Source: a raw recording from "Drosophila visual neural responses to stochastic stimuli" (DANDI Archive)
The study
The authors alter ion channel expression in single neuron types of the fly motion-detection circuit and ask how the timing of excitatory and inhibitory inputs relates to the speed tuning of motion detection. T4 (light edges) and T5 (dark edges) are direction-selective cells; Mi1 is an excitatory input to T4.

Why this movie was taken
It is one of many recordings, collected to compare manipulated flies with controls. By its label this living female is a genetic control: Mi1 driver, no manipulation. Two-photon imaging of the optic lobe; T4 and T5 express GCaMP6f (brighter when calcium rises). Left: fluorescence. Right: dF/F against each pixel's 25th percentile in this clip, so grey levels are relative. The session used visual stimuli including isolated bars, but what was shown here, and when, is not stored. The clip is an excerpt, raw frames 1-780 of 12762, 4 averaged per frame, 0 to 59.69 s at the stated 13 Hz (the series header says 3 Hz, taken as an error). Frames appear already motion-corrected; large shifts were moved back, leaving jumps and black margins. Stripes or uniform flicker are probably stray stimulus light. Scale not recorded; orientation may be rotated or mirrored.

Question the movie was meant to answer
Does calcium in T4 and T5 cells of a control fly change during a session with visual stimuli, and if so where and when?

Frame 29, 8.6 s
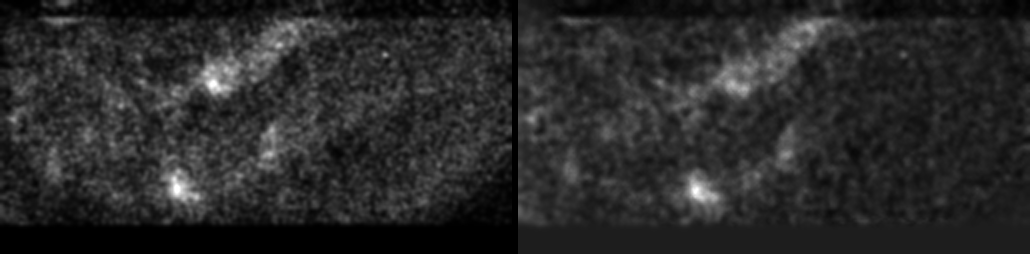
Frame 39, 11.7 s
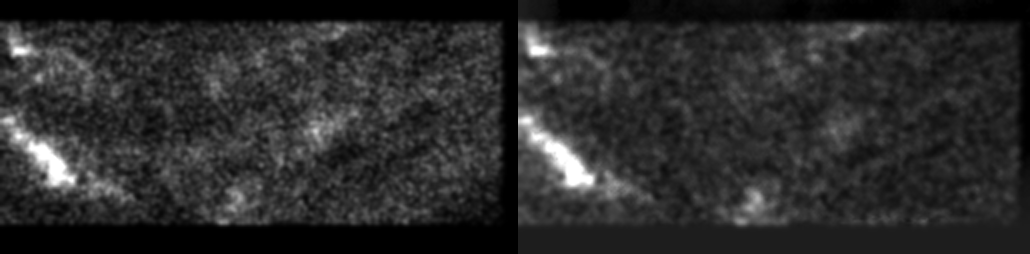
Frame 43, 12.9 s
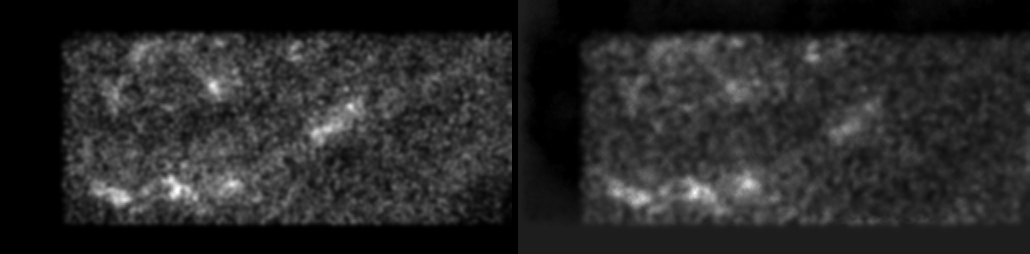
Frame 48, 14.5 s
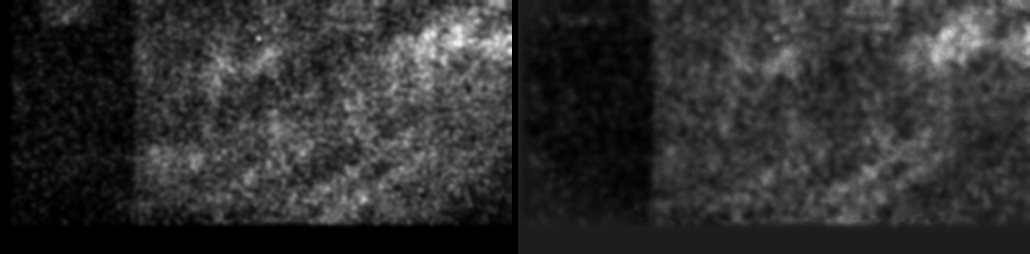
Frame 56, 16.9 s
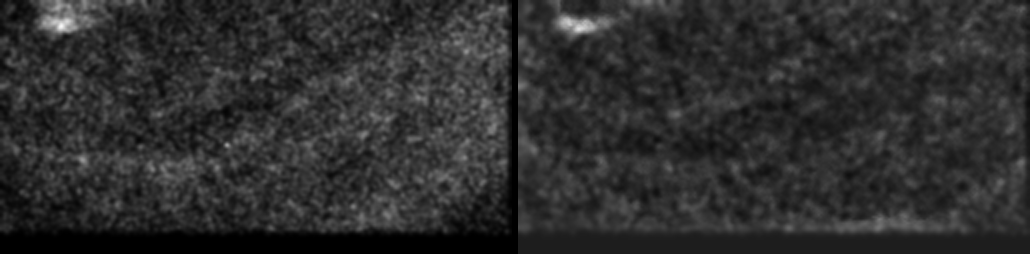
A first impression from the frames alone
Episodes fit a hidden clock of about 12 s in four slots, with waves in one direction starting about 3 s late in their slot. Seen: activity starts at about 8.0, 32.6, 44.9 and 57.0 s, and the two waves from the compact-structure end start at 11.4 and 23.4 s. Arithmetic: the first set falls near multiples of 12.2 s (8.0, 20.3, 32.5, 44.8, 57.0), although nothing clear happens at 20.3 s. The two same-direction waves are 12.0 s apart, each about 3.2 s after a slot start, whereas the two opposite waves start at their slot start. Inference: four stimuli cycle in about 49 s. This patch of the retinotopic map would cover one side of the display, so an edge moving one way reaches it early and one moving the other way reaches it about 3 s later. Together with the even background (rising in slots 1 and 3, falling in 2 and 4), the slots could be light and dark edges in each of two directions. That would recover an unstored stimulus schedule from the neurons. The 44.0 s flare comes before its slot and is not explained.

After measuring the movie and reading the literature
Fly motion cells reveal the hidden stimulus timetable
In six of six flies, calcium in motion-detecting brain tissue and stray screen light follow the same 12-second timetable, and in four of the six, calcium waves run one way in two slots and the opposite way in the next two.

The decisive test, a stable 49 s period later in the recording, could not be run: the clip holds 1.06 cycles. Within it, the best match to the last 2.5 s lies 49 s earlier in 4 of 6 flies; one fly slightly prefers 24.6 s and one shows no match.

T4 and T5 cells report moving light and dark edges and are laid out as a map of the visual field, so an edge crossing the eye should send a calcium wave along the tissue, and an opposite edge should send it back. The first reader proposed such waves on a hidden 12 s clock.

The clock is real. In the main movie activity rises near 8.0, 32.6, 44.9 and 57.0 s, with left-end waves from about 11.4 and 23.4 s. Background fits give 12.0-12.6 s slots in 6 of 6 flies, although the fit imposed alternation. Without that model, all six backgrounds align in absolute time within 0.6 s and oppose each other at a 12.2 s shift. Off-tissue corners alternate too in 3 of 3 movies that have one, so much of the diffuse signal is stray screen light. The seemingly silent 20.3 s slot starts with falling light.

The directions are less universal. Waves run rightward in two slots and leftward in the next two in 4 of 6 flies; 16 of 24 fly-slots are individually significant and none significantly reversed. Two of six blank windows with enough data also gave p<0.05, and two slots of the main movie lose significance with uniform windows. If a passing edge explains the 3 s delay, latencies for opposite directions should mirror each other. They do in both main-movie pairs (sums 6.8 and 7.0 s), but across flies only in 4 of 6 light pairs and 2 of 6 dark pairs (guided windows). The edge account is therefore well supported in the main movie and other4, and incomplete in the group.

Averaging four raw frames limits timing to 0.31 s, and re-registration of 222 raw frames in the main movie can distort positions. Neither explains other4, which has no shifted frames and the same waves. The dF/F panel mixes stray light with calcium, so a whole-field median was subtracted. Excerpting could make a longer sequence look like four slots.

An early response in slot 1, absent from slot 2, is unexplained. The 44.0 s flare may be the next wave's leading edge (inference). Edges, polarity, axis and purpose are untested, because the stimulus file is missing and the paper could not be opened. Opening T4/T5 sessions with moving ON and OFF edges is stated practice elsewhere (PMC13211874). The finding helps data reuse but is biologically ordinary, and is claimed only for the first minute of these six flies.

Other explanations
1. Spontaneous activity with an accidental period. Against: same absolute times in 6 of 6 flies, off-tissue light in 3 of 3. About 1%.

2. Registration or motion artefact. For: main has 21 frames with large black margins and 222 shifted raw frames, which can distort x positions and latencies. Against: other4 has no margin frames, no large shifts reported, and shows the reversal and both mirror tests. About 1% for the main result.

3. All stray light. The diffuse signal largely is. Against: layer-bound waves reverse after whole-field subtraction in 4 of 6 flies. About 2%.

4. Longer sequence, with slot 5 only resembling slot 1. For: 2.7 s seen; the 49 s lag is not best in 2 of 6; map correlation of slot 5 with early slot 1 is only 0.10 in other5 and 0.42 in other6. Against: 0.76, 0.90, 0.78 and 0.61 in main, other2, other3 and other4. About 25%.

5. Slot 1 contains two stimuli, or a second response type, explaining its early part. Not excluded; about 12%.

6. Delay from slow neural dynamics, not edge position. Against: same-direction light and dark slots differ by a median of 0.11 s in main, and latency changes along the tissue. About 5%.

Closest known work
Nearest opened paper, PMC13211874 (passages): T4/T5 recordings always started with ON and OFF edges moving in four directions (20 deg/s) to choose regions automatically. Same: likely kind and purpose of stimulus. Differs: another laboratory, speed and number of directions, with known timing. What is left as new is only the timetable of this dataset.
PMC5047565 (opened, passages): T4/T5 terminals as topographic maps activated by motion in each direction; gratings, no travelling edge waves.
PMC8371135 (opened, passages): filtered projector light and saved time stamps to align stimulus and imaging; no schedule recovered from the movie.
PMC5582866 (not opened; abstract): T4 responds to brightness increments, T5 to decrements, four directions.

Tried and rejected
Automatic darkest-3% mask as 'off tissue': it fell inside the field in main, other4 and other5, and some crossing times there are inconsistent; corners were used instead. Half-level crossings in main alone are noisy (12.09 +/- 0.78 s). Wave direction over full slots was confused by the early slot-1 response; narrowed windows were therefore tested against uniform windows, shuffled columns and blank windows. The mirror latency sum was first given as holding 'in every fly'; the shuffle test does not support that and it is withdrawn. A longer autocorrelation over 12762 raw frames was impossible here. The literature search on recovering timing gave nothing relevant.

